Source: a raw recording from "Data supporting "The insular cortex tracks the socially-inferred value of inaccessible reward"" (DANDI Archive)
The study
Male mice learned that a cue predicts a chocolate milkshake reward. On separate days the cue came with the reward out of reach while three, one or no other mice could get it; each session was followed by innocuous and painful stimuli. The authors ask how the anterior insular cortex represents a reward only others can reach, and whether exclusion changes responses to pain.

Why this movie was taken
It is one of many sessions, from the tone-only control, in which no mouse can reach the milkshake. Awake wild-type C57BL/6J male Cage20-M2, intermediate social rank. A head-mounted one-photon miniscope images GCaMP7f (brighter when neurons are active) through a GRIN lens. Left: fluorescence, fixed contrast. Right: dF/F of the same field against each pixel's 25th percentile in this clip, -4.0% (black) to +46.1% (white). The clip covers 59.67 s, starting 35.4 min into a 66 min recording; 180 frames, about 0.33 s apart, each averaging 5 raw frames. Cue times and scale are not given. The stored movie was motion-corrected, 8-bit and apparently spatially filtered, so dF/F is only relative and dark halos may be artefacts. The clip was not chosen for its content and may be uneventful.

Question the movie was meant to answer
Which cells in the insular field change fluorescence during this control session, when, and how strongly?

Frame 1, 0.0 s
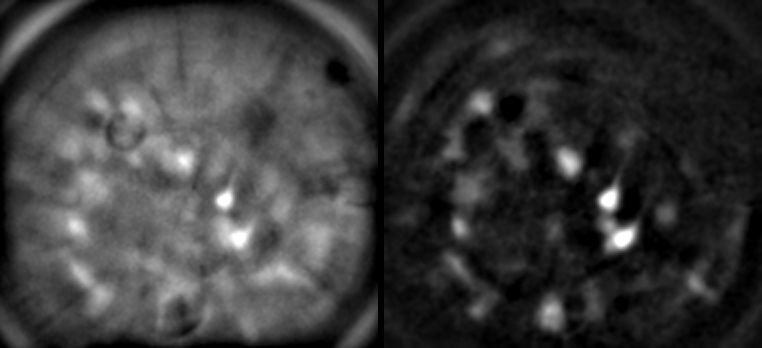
The clip opens with a sparse subset of anterior insular neurons already active. The two most active lie close together near the field centre, both at the top of the dF/F scale, so their calcium is at least about 46% above their own baseline in relative signal. One tapers into a thin process, probably a proximal dendrite, which suggests a pyramidal cell filled with GCaMP7f. A third neuron nearby is almost as active, at about 39%. One cell in the upper cluster is at about 30%, as are two blurrier sources, one along one side and one at the lower margin, probably somata above or below the focal plane.

When an insular neuron fires, voltage-gated channels admit calcium, GCaMP7f binds it and brightens, then dims as calcium is pumped out. In mouse visual cortex the indicator usually loses half its signal within a few tenths of a second after a stimulus ends [PMC10060165], so brightness tracks recent spiking, not single spikes. The anterior insula is known from other work to combine bodily, taste, reward, pain and social signals. Here no mouse can reach the milkshake, so this session shows the activity present without anyone's reward, against which exclusion can be compared.

Most of the field is near baseline. The dark patches beside active cells could be filter halos or cells quieter now than later, so I would not call them inhibition. These cells were active before the clip began, and without cue times their trigger is unknown.

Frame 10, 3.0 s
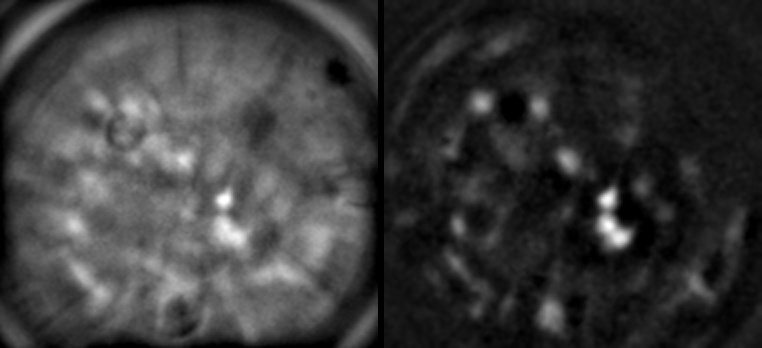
Two further insular neurons become active while the cells that opened the clip begin to clear their calcium, so activity is turning over cell by cell instead of the whole field rising together. The neuron wedged between the two brightest cells was only moderately bright at first. It climbs from about 2 s to near the top of the dF/F scale by 3 s, a rise spread over about a second that probably reflects a train of spikes adding calcium faster than it is removed. A second neuron, in the upper cluster, emerges over the same period.

Meanwhile the lower of the original pair dims gradually, the third neuron falls by about a third, and the presumed dendrite fades, as expected if firing has slowed and pumps are extruding calcium. Overlapping rises could mean shared input, but two cells cannot establish that.

The persistent dark patch in the upper cluster overlies a spot that is bright in raw fluorescence, which favours a cell currently below its usual level, though a halo remains possible.

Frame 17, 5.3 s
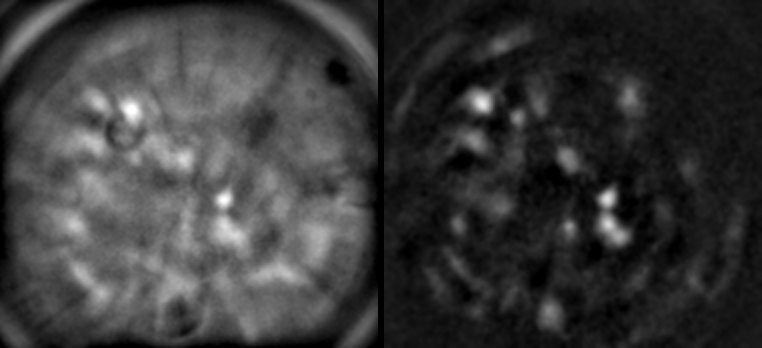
Activity shifts from the central trio toward the upper cluster, still cell by cell. One neuron beside the persistent dark patch climbs from moderate to near the top of the dF/F scale by about 4.0-4.7 s and stays high, so firing probably continued for a second or more. Its counterpart across the patch fades by 4.0 s. The central trio dims slowly, including the late-rising wedged neuron, consistent with slowing spikes and calcium clearance.

The dark patch shrinks and is nearly gone by 5.3 s, while the spot beneath it becomes brighter in raw fluorescence. A halo from the rising neighbour should have deepened, so this supports a neuron returning from an unusually low calcium level, though the other neighbour's fading may contribute.

Several weaker sources appear from about 4.7 s: two in the upper cluster and a compact one beside the trio. A blurrier source, probably out of focus, had risen by 4.0 s. These staggered onsets give little sign of a single common trigger.

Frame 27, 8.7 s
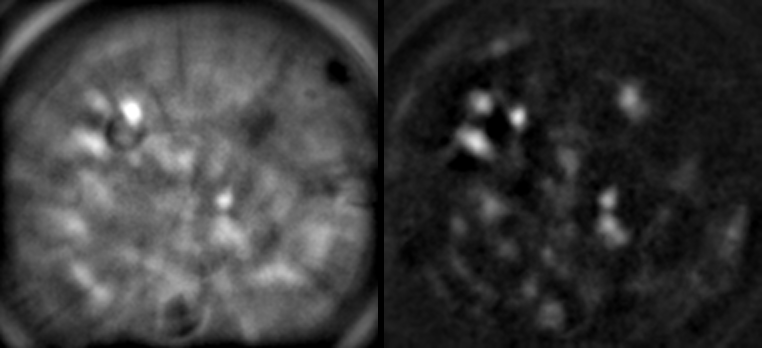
Two neurons in the upper cluster begin a new bout of activity within about a second of each other, while most cells that were active earlier clear calcium. The lower of the two strengthens slightly by 8.0 s. Both then jump to near the top of the dF/F scale by 8.7 s, and both brighten in raw fluorescence. A rise this fast, after more than two seconds at a moderate level, suggests a fresh burst of spikes. Shared input is possible, but their upper neighbour keeps dimming, so the cluster is not activated as a unit.

The central trio fades slowly, and the compact source beside it is almost gone by 7.7 s, consistent with reduced firing and calcium removal. The blurry source on the opposite side of the field stays elevated, probably through continued firing.

The dark gaps beside the two risers deepen as they brighten, favouring filter halos there. The bright raw spot previously linked to a dark patch probably belongs to one riser, which fits its recovery from low calcium.

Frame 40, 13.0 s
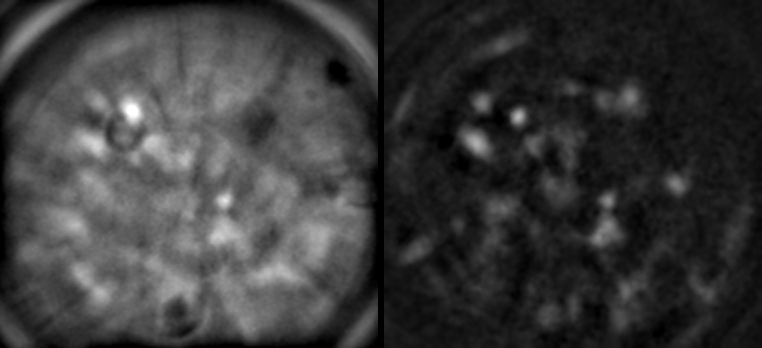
The upper-cluster neurons come down from their burst while weaker cells take over elsewhere, so activity keeps turning over without a field-wide event. All three cluster cells dim gradually over about four seconds, losing only a quarter to two fifths of their signal. That is slow for GCaMP7f clearance alone [PMC10060165], so some firing probably continued as calcium was pumped out. The dark gap between them shrinks as they fade, further support for a filter halo.

Below the cluster, a broad source strengthens abruptly between 9.3 and 10.0 s, to about 24%, then eases to about 15% by 13.0 s. It was probably a short burst with slow recovery, in a cell out of focus or in overlapping cells.

In the central trio, the upper neuron keeps fading, while the lower signal loses one flank and gains the opposite one from about 10.7 s. An overlapping neighbour probably became active there.

A small source on the far side rises, dips and strengthens again by 13.0 s, and another appears beside the blurry upper source from 12.0 s. Their separate timing again argues against one shared trigger.

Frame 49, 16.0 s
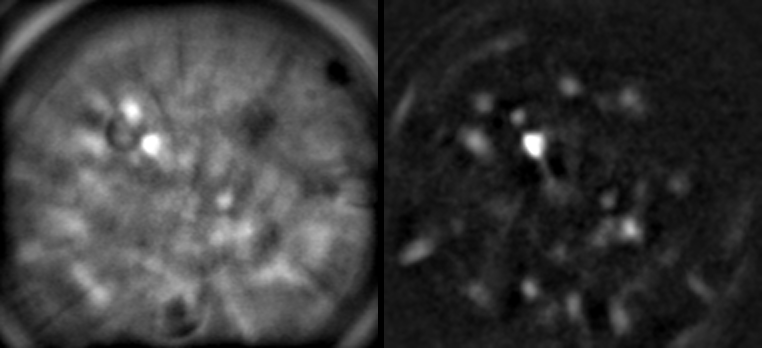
A neuron just below the upper cluster enters a strong bout of activity. Its soma climbs from moderate at 13.3 s to the top of the dF/F scale by about 15 s and is still brightening in raw fluorescence at 16.0 s. This long climb suggests repeated spiking that adds calcium faster than the cell removes it. A thin process becomes clear from about 15 s, probably a proximal dendrite filled with calcium by back-propagating spikes; its later appearance may only reflect a weaker signal. The dark flank beside it deepens with the rise, as a filter halo would.

In the central group, the broad lower signal fades while a separate neighbour emerges at 14.7 s, peaks around 15.3-15.7 s and dims slightly, strengthening the case for several overlapping cells there.

An elongated source at the field's edge and two near the lower margin climb together from about 13.0 s and peak near 14.3-15.0 s, although the edge source lies far from the other two; a third marginal source starts only around 15.7 s. The upper-cluster cells and the small far-side source keep fading. Some distant cells thus rise at about the same time and others separately, and without cue times their cause stays unknown.

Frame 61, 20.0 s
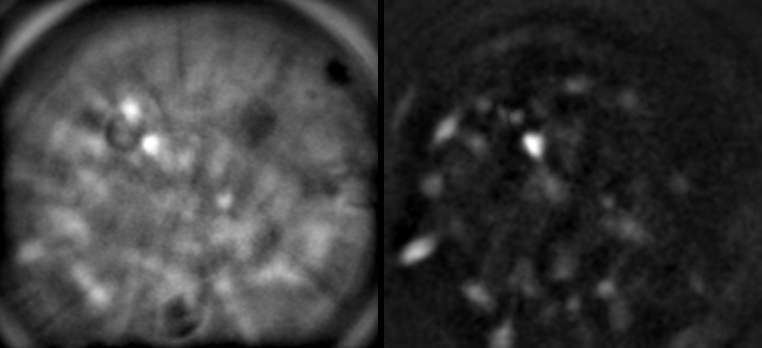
Activity moves to neurons around the periphery while the strongly active cell below the upper cluster starts a slow recovery. Its soma stays at the top of the dF/F scale, but the saturated core shrinks from about 18 s and raw fluorescence eases. A decline this slow probably means firing continues at a lower rate while calcium is pumped out. The thin process fades more than the soma, leaving a diffuse patch at its far end that may be a separate out-of-focus source. The dark flank fades too, again as a filter halo would.

On the side nearest the upper cluster, a round neuron appears at 18.0 s, peaks near 18.7 s and is already dimming when its elongated neighbour strengthens at 20.0 s. The elongated edge source dims until about 18 s, then brightens beyond its 16.0 s level, a second bout of activity. A tapered source at the lower margin appears by 18.7 s and persists. The central group keeps fading, so recruitment remains staggered.

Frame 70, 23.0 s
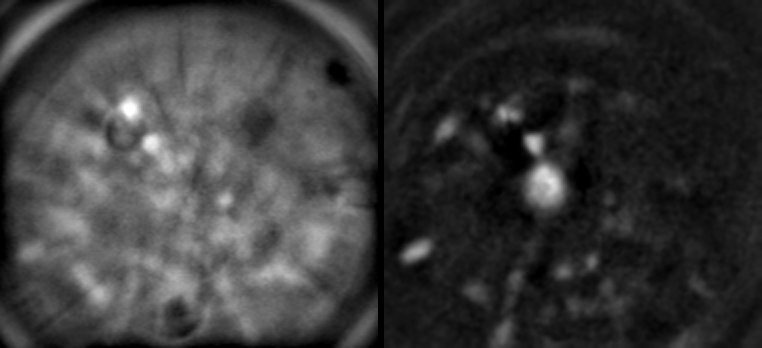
A separate source just below the strongly active neuron begins a sustained bout while that neuron keeps recovering. It strengthens from a diffuse patch at 20.7 s to a broad, bright disc near 39% by 22.7-23.0 s, and its raw fluorescence rises too. This climb over two seconds probably reflects repeated spiking. The disc is about twice as wide as its neighbours, so it may be a soma out of focus or several overlapping cells. Its opposite course from the fading neuron marks it as a separate source.

Faint strands run between the disc and the lower margin at 20.7 and 21.3 s, weaken by 22.7 s, and one thickens again at 23.0 s. The two early strands each end at a small marginal source, and the later one flares with its source, so they are probably dendrites of marginal neurons pointing inward, not of the disc; GRIN-lens aberration can also draw peripheral cells out radially.

Two upper-cluster sources rise modestly. Near the lower margin, a compact source with its own thin process flares around 20.7 s and loses about half its signal by 22.0 s. The elongated neuron near the upper cluster peaks at 20.7 s before dimming, as the edge source does more slowly, so turnover remains staggered.

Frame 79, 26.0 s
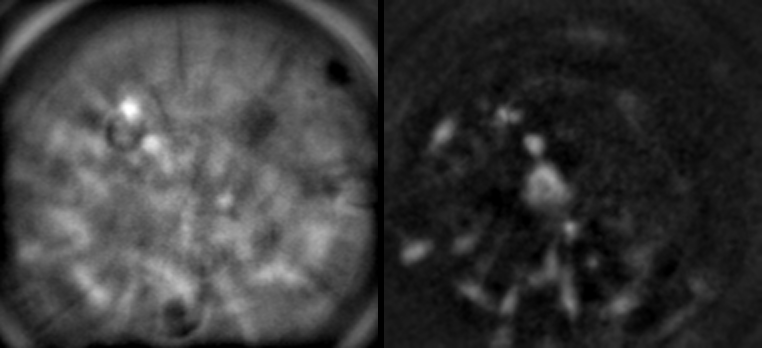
Activity shifts toward the lower margin as the broad disc passes its peak. The disc dims gradually from about 24 s, probably because spiking slows while calcium is pumped out. It fades unevenly, leaving a skewed outline with a dimmer centre; overlapping cells would explain this, although a GCaMP-poor nucleus could add to the dim centre.

One strand below it sharpens with the tapered marginal soma at its outer end, which peaks at about 28% at 24.7 s and is down to 16% by 26.0 s. This pairing, while the disc declines, favours a marginal neuron with its own inward dendrite, though GRIN-lens aberration can also stretch peripheral somata radially. A parallel strand brightens with a neighbouring marginal source around 23.3-24.3 s, which fits the same reading.

Beside the elongated edge cell, a source rises by 25.0 s and soon dims. Between 25.0 and 26.0 s, a compact source just below the disc and several elongated ones near the margin strengthen together. Shared local input could do this, but so could chance overlap; sideways tissue movement is too small here to produce it. The upper cluster does not join in.

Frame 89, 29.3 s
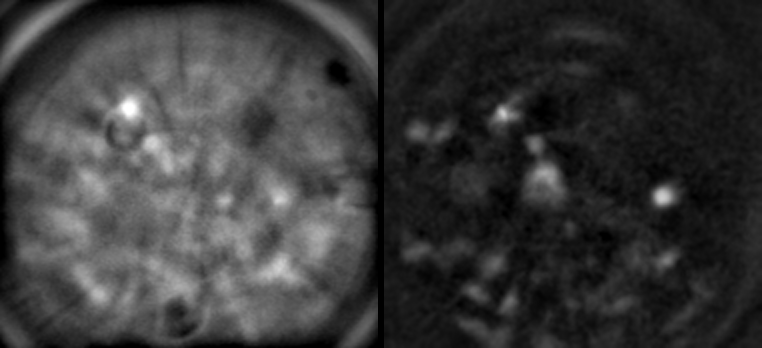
A neuron on the side of the field opposite the upper cluster starts a strong bout of activity while the group near the lower margin falls quiet. Its soma is at about 10% at 27.7 s, clear by 28.3 s and near 35% dF/F at 29.3 s, with raw fluorescence rising too. A climb over about 1.5 s probably reflects a train of spikes. A weaker source on the same side emerges by 29.3 s.

The marginal sources dim broadly together by 27.7 s, which keeps shared input possible. The tapered member then brightens again abruptly at 28.0 s without most of its neighbours, so at least that cell seems to be driven separately. The compact source below the disc fades steadily, as expected of calcium clearance.

The disc's upper part stays bright as its lower part dims, strengthening the case for overlapping cells. One upper-cluster source strengthens from 28.3 s to about 30%, and a round cell appears for the first time at the field's edge, beside the fading elongated neuron, at about 29 s, so activity remains dispersed.

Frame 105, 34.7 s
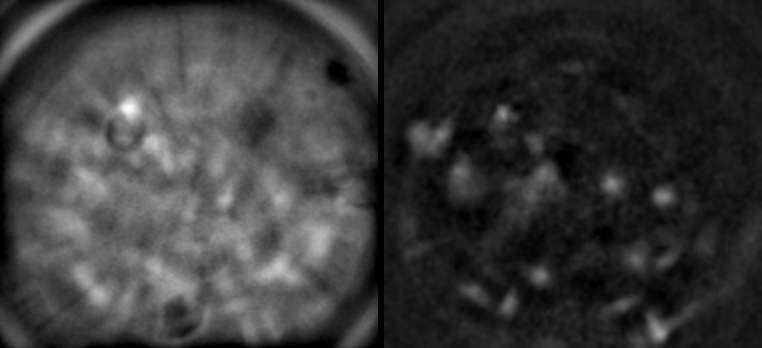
Activity spreads to several new sites while the neuron opposite the upper cluster recovers. Its bright soma shrinks and dims from about 31 s, slowly enough that reduced firing probably continues as calcium is pumped out. A neuron between it and the disc emerges at 32.0 s, is strong by 33.0-33.7 s, then eases, so neighbours again follow separate time courses.

Near the lower margin, a tapered cell that had faded by 31.0 s rebounds abruptly by 32.0 s, peaks near 33.0 s and declines: probably a brief new burst. Opposite it, a long streak strengthens from 31.0 s, then its outer end becomes the brightest, forked part by 33.7 s. This could be a process joined to a soma, or overlapping cells stretched by lens aberration.

The disc's broad lower part fades, leaving its upper part and a diffuse trail toward the lower margin, further support for overlapping sources. A compact cell near that margin and a broad source below the edge pair rise from about 33 s, keeping recruitment dispersed.

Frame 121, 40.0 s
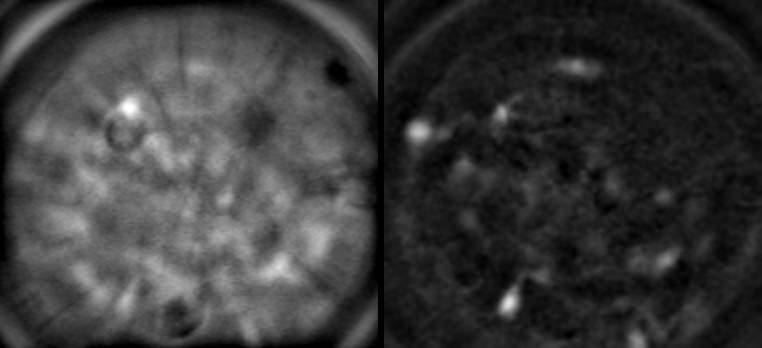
Activity concentrates in a few well-separated neurons around the periphery while the centre grows quiet. The edge pair splits: its round member climbs between 36.3 and 38.3 s to about 35% dF/F, probably through a train of spikes, while its elongated neighbour fades. A source in the previously quiet outer region beyond the upper centre emerges at 36.3 s and stays elevated from 38.3 s. An elongated cell on the opposite side strengthens around 37.3-38.3 s, then eases.

The tapered marginal neuron flares at 35.7 s, dims by 37.3 s and brightens again, suggesting two bouts of firing. A thin process from its tip shows faintly in the first bout and clearly in the second, so it is probably that neuron's own dendrite, although it runs toward a compact neighbour.

The disc and the two neurons opposite the upper cluster keep clearing calcium. The dark patch beside the disc stays deep through 36.3 s as the disc dims, so a halo alone fits poorly. Fine edges at 40.0 s suggest slight tissue movement, making the faintest changes there uncertain.

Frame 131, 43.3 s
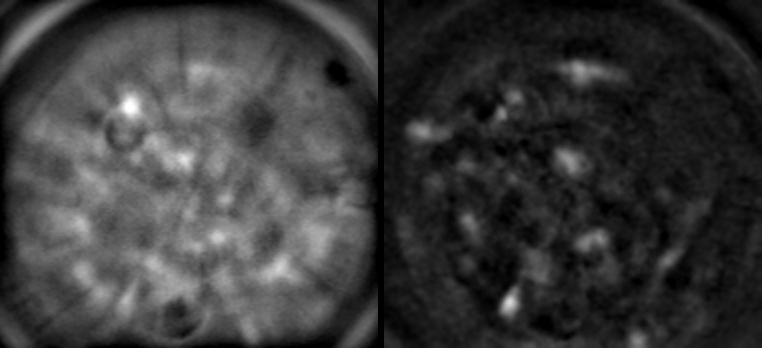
Activity returns to the quiet centre as one neuron begins a new bout between the upper cluster and the middle of the field, at the site of the third cell in the opening trio. Its signal is faint at 41.0 s, clear at 41.7 s and about 24% by 42.3 s, then holds to 43.3 s with brighter raw fluorescence. That fast rise and plateau probably reflect a spike burst followed by continued firing. A source lower in the centre climbs more gradually from 41.0 s and broadens by 43.3 s, so the two seem to be driven separately.

At the edge, the round neuron clears calcium while its elongated neighbour stays weak. A round source inward of them, last seen near 18.7 s, returns briefly at 42.0 s, again showing separate time courses. The outer source beyond the upper centre reaches its strongest level so far. The tapered marginal neuron stays active although its thin process fades by 41.7 s. Dendritic calcium signals decay faster than somatic ones in mouse visual cortex [PMC6974354], but this loss leaves their link less certain.

In the upper cluster, a compact spot joins the dimming cell at 42.3 s, reaching about 17%. Sideways movement is too small to account for that, so a further neuron probably became active.

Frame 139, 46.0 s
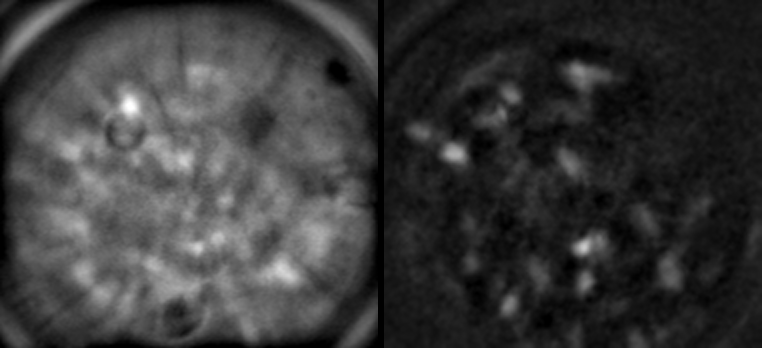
One member of the lower-centre pair begins a stronger bout while its partner stays moderate, so the broadening seen earlier was probably two overlapping neurons. The member nearer the tapered marginal cell brightens by 44.3 s and nears 40% dF/F around 45.0-45.7 s, with raw fluorescence rising too. A compact source just below it appears only at 45.7 s and strengthens by 46.0 s, a later, probably separate onset.

Inward of the edge pair, another round neuron rises abruptly from 45.0 s and is bright by 46.0 s, suggesting a spike burst. It is not the round edge neuron, which sits about two cell widths away and keeps clearing calcium at the same time. The edge pair's elongated cell, the upper central neuron and the tapered marginal neuron also dim.

On the opposite side, the streak fades while a compact source grows at its end from 44.3 s. Their opposite courses favour overlapping cells over one soma with its process. Fine edges shift between 43.7 and 44.3 s, so movement may explain some of the faintest changes around the upper cluster.

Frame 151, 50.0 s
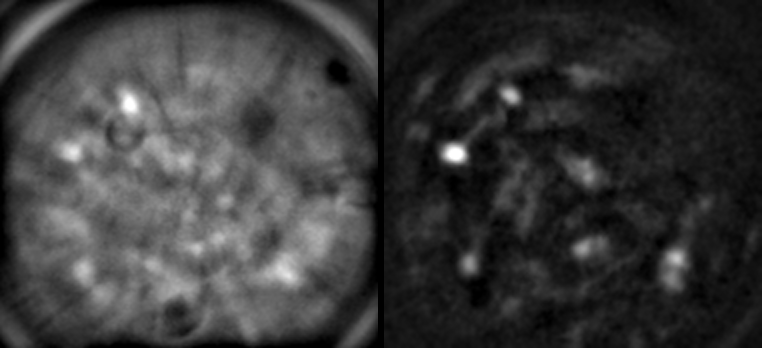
The round neuron inward of the edge pair enters a second, stronger bout, while a smaller neuron below it, near the margin, fires in two bouts. The round cell peaks at about 34% near 46.3 s, eases to 27% by 47.3 s, then reaches the top of the dF/F scale by about 48.3 s and holds, with raw fluorescence rising too, probably through a burst followed by continued spiking. A thin process extends from it toward the upper cluster from about 48 s and is clearest by 50.0 s. It may be a dendrite filling with calcium through back-propagating spikes.

The smaller neuron and a long process reaching toward the centre brighten together at 46.7 s, dim around 48.0 s and return at 48.7-49.3 s. This repeated pairing favours one cell with its dendrite, though a diffuse source beside the process clouds its inner end.

An upper-cluster neuron rises abruptly by 47.3 s in both signals, to about 40% at 48.0 s, then eases, far more than sideways movement could produce. The lower-centre pair and the compact source below it fade. From about 49 s, one half of a two-part source on the opposite side and an elongated source beside the upper cluster also brighten. Broad curved bands near the lens edge at 50.0 s may reflect movement.

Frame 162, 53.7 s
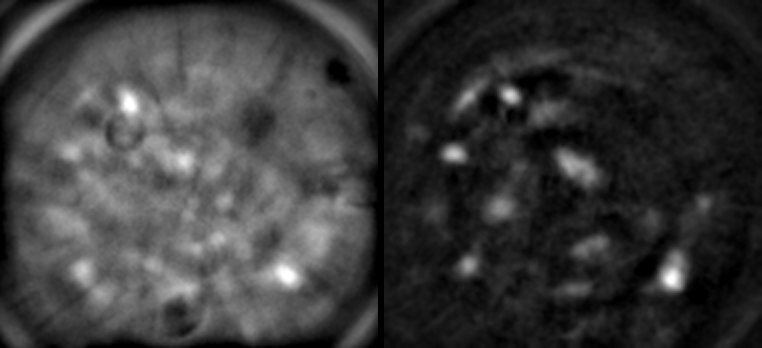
The inner round neuron comes down from its strongest bout while activity builds in the upper centre and on the opposite side of the field. Its soma dims slowly from about 51 s as its thin process fades almost completely by 53.0 s. That order suits a dendrite clearing calcium before its soma, but weak signals also vanish first.

The upper central neuron revives by 51.3 s and strengthens through 52.3 s, with raw fluorescence rising too; its signal then spreads along one flank by 53.7 s, perhaps an overlapping neighbour. An elongated source beside the upper cluster climbs steadily to about 29% near 52.5 s, and an upper-cluster neuron brightens again from 53.0 s. On the opposite side, the outer half of the two-part source overtakes the inner half and nears the top of the dF/F scale by 53.0 s, favouring two overlapping neurons.

The smaller marginal neuron and its long process brighten a third time near 51.0 s and then dim together, again consistent with one cell. At 53.7 s a round source appears within the diffuse area beside that process while the process stays weak, so it is probably a separate neuron. Recruitment remains dispersed.

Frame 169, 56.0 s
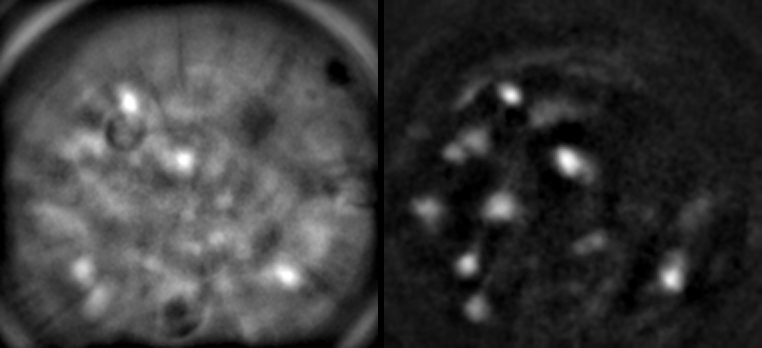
Several neurons on the edge-pair side of the field become active within about a second. The round neuron inside the diffuse area and a source outward of it strengthen from 54.0 s, as the smaller marginal neuron enters another bout; all three are strong by 55.3 s. A cell nearer the margin emerges at 54.7 s and is clear by 55.3 s, brightening in raw fluorescence too. Shared local input could explain this, but onsets differ slightly, chance overlap is possible, and no cue time is known.

A thin process from the round neuron, clearest at 55.3 s, points away from the marginal cell, so the long process I assigned to that cell may combine both neurons' dendrites.

The inner round neuron keeps clearing calcium as its neighbour becomes active again: this is the lower cell of the upper cluster, which burst near 9 s. One end of the upper central source climbs sharply from 55.0 to 56.0 s, in raw fluorescence too, while its other flank dims, supporting two overlapping neurons. An upper-cluster neuron also rises afresh from 55.7 s, so activity is not confined to one side. The two-part source opposite begins to decline.

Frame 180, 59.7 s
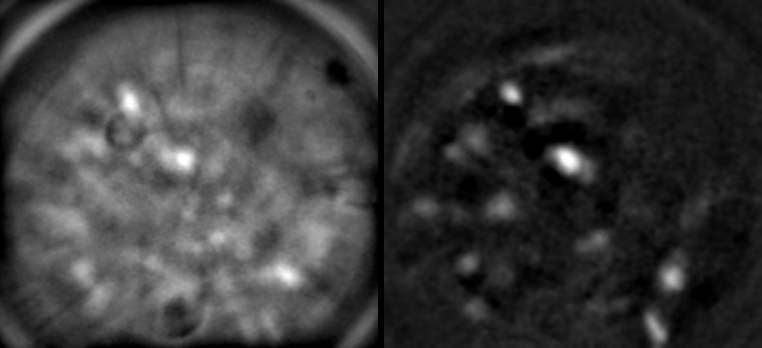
The neurons recruited on the edge-pair side clear calcium together, while firing persists in the upper centre and resumes near the lower margin. The round neuron, the source outward of it and the two cells nearer the margin dim steadily over about three seconds. A near-simultaneous decline fits a shared input ending, but separate clearance would look similar. The round neuron's process is visible at 56.7 s and almost gone by 58.3 s, before its soma, as expected of a dendrite, though weak signals vanish first. Two faint sources among these cells, seen from about 57 s, are weak again by 59.7 s.

The upper central source stays at the top of the dF/F scale, probably through continued spiking. Its flank fades by 58.0 s and partly returns by 59.7 s, again suggesting an overlapping neighbour. An upper-cluster neuron also nears the top of the scale at 56.7 s, then eases slowly. Near the lower margin, beyond the slowly dimming two-part source, an elongated source emerges at 57.3 s and strengthens to about 28% by 59 s, in raw fluorescence too. It occupies the site of the forked outer end of the streak active near 34 s, so the same neuron is probably beginning another bout.

The clip thus ends as it began, with sparse, shifting activity that cannot be tied to a cue.

